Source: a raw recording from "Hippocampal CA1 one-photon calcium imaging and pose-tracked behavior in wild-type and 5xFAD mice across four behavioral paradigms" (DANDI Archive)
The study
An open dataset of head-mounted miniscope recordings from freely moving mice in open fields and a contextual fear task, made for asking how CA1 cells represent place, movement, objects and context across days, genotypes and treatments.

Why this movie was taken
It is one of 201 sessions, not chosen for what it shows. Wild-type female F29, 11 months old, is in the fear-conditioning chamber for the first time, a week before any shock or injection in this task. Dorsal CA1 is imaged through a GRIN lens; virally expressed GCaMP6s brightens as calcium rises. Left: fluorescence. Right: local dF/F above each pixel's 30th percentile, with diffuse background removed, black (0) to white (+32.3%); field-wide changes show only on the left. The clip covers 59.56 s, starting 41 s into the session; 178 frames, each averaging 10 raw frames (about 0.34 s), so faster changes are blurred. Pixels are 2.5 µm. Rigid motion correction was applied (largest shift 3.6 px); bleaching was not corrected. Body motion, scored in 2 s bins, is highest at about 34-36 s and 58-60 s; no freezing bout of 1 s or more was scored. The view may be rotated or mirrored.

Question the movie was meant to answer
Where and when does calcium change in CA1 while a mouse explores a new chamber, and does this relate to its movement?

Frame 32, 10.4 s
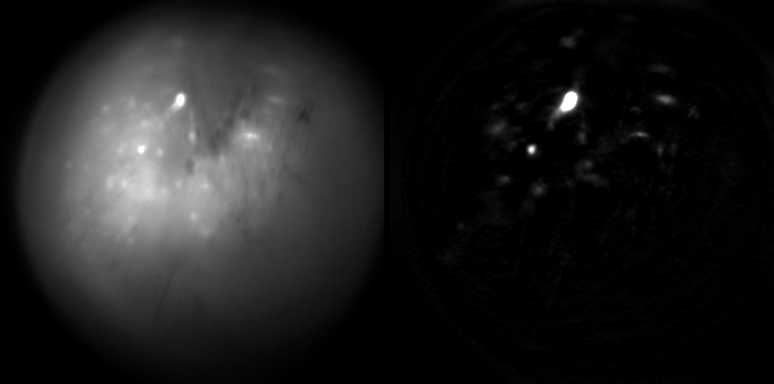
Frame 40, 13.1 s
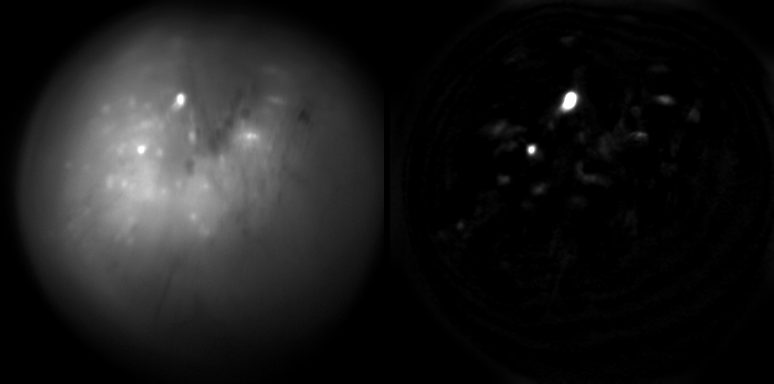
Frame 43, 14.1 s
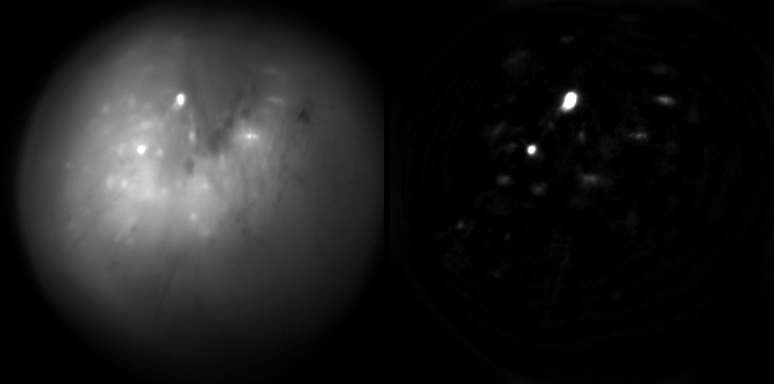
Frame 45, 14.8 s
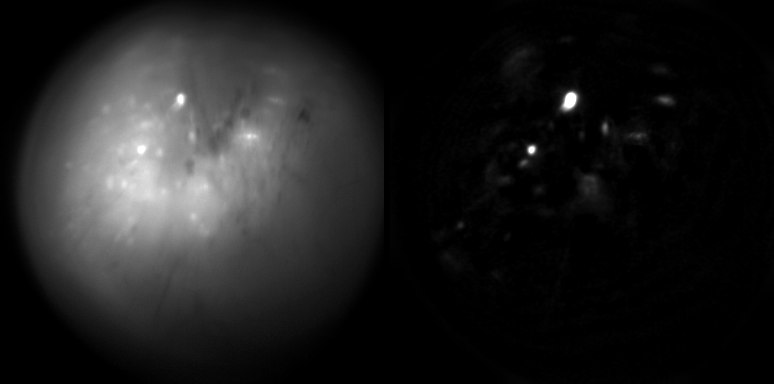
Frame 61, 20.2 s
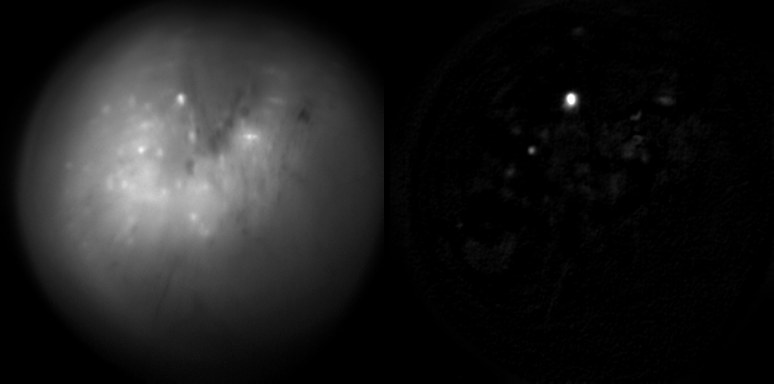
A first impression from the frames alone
A cell brightens at 8-10 s and stays bright for about 50 s, almost hidden in dF/F. The raw spot brightens at about 8-10 s (measured in the notes as 17% to 31% above its surroundings) and is still prominent in every later raw sheet frame. It is high for more than 70% of the clip, so the 30th-percentile baseline absorbs the rise and dF/F shows only edges, stripes and a peak at 42.4 s. This may be the longest event in the movie, and the display suppresses it. GCaMP6s after an ordinary burst falls in seconds. A plateau this long suggests tonic firing (interneuron), impaired calcium extrusion, a glial cell, or a lasting change in focus.

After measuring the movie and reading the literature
One CA1 spot stays bright about 45 seconds
In a mouse exploring a new chamber, one cell-sized spot in the hippocampus brightened over about five seconds, stayed bright for more than 40 seconds and then partly faded, and the movie's percentile baseline hid more than half of the rise.

What could not be tested comes first: no spikes, cell-type marker, animal position or full-session trace were available, so neither the cause nor the cell type is known.

A bright, elongated body lies beyond the vessel fork from the crowded cells in this wild-type mouse's CA1. The first reader said that it brightens at 8-10 s, stays bright for about 50 s and is almost lost in dF/F. The pixels mostly agree. Its local contrast rises from 32 at 1-5 s to 60 over 12-43 s, then falls, with about 47% of the rise left at 55-59 s. It starts near 5 s, so it is a ramp, not a step. It spends 42-45 s above half-maximum for eight choices of ring. One earlier scan that divided by a wide local average gave only 15.8 s, and the end of the event is not sharp.

It is the only one of 29 active spots in this movie with a run of 40 s, and one of 2 in 262 over six movies. The other is in F36, another wild-type mouse, where a round body stays flat for more than 20 s and fades late. Two neighbours there did not rise with it but were also dimmer at the end, so part of that fade may be shared. Four other movies have none.

Focus and motion do not explain the rise. Image shift does occur at onset, and raw profiles narrow, but band-passed width is stable and frames matched for shift differ by 21-26 units. The two lobes rise together (r=0.97) and the rise and fade share a map (r=0.93), yet within the plateau they correlate at only 0.55, so two sources are not excluded.

Processing matters in one direction. Averaging 10 frames blurs single bursts and could make a train of them look smooth; the 60 s excerpt prevents seeing the earlier baseline or the return; the 30th-percentile baseline hides 57-65% of the rise. None of these could create the raw increase.

The simplest reading is repeated or tonic firing of a neuron joined by slow calcium decay; a nearby cell decays with a time constant of about 14 s. Slow calcium clearance is the main rival.

The nearest paper opened, PMC11265795, reports plateau-like CA1 calcium after viral expression, but in large moving patches. What remains new is a rare compact source, with no known cause. No source paper was found. The practical value is a warning about short-window percentile baselines.

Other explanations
1. Slow calcium clearance or strong indicator buffering in a highly expressing cell of an 11-month-old mouse: about 25%. For: decay tau about 14-20 s in two sources. Against: a graded rise over 5 s still needs repeated entry. Not separable here.
2. Glial cell or process: about 8%. For: slow rise; CAG is not neuron-specific (established knowledge). Against: compact, no spread. Untested.
3. Two overlapping sources (249 and 255): about 7%. For: within-plateau correlation only 0.55, and the late fade is narrower (6.3 px). Against: overall r=0.97, similar remaining fraction (0.48 and 0.55), rise and fade maps r=0.93.
4. Focus, tilt or residual shift: about 4%. For: 0.7 px shift at onset, raw width change, 4% texture rise in lower-left vessels. Against: matched-shift frames, stable band-passed width, nearby texture within 2%.
5. Clipping, bleaching or the display as the cause of the raw rise: below 1% (12 clipped pixel-frames, wrong sign for bleaching). The near-absence in dF/F is itself a baseline effect.

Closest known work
PMC11265795 (opened at passages), the nearest: plateau-like CA1 calcium activity after AAV-synapsin GCaMP expression, in 200-300 µm patches moving at 5-25 µm/s over dozens of seconds. Same: CA1, viral GCaMP6s, plateau-like. Different: here one compact source, no travelling patch, CAG promoter. What is left as new is only that single compact sources (2 of 262) do this, cause unknown.
PMC8775446 (opened at passages): AAV-DJ-CAG-GCaMP6s in mouse CA1 with a miniscope; events are fitted as fast rise and slow decay above a noise threshold. It could miss a plateau (inference); none is described in the passages.
PMC12483510 (opened at passages): large somatic calcium transients when place fields form; no event of about 45 s in the passages.
PMC9205633 (opened at passages): Minian subtracts a minimum projection and fits a constant baseline, which should absorb less of such an event (inference).
PMC6428725 (opened): only its reference list matched, naming Czurko 1999 on sustained activation of CA1 pyramidal cells in a running wheel, a lead not read.
PMC12405281 (opened at passages): CA1 miniscope in 5xFAD; no plateau events in the passages. PMC7794019 (opened at passages): minutes-long calcium after stroke by fibre photometry, not comparable.

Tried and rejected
The first scan flagged false positives beside bright neighbours (main 192,93; other4 211,128), shown by negative difference images, and was replaced by the stricter count in a check. Weak slow rises in F29 open field (263,116 and 238,129) fail that stricter count. My earlier statement that F36's neighbours were unchanged was by eye and is withdrawn after measurement. Local factorisation tracked the image shift and was not used to count cells. An exponential fit to aperture flux failed (negative tau). Clipping as the cause of F36's flat top was rejected.

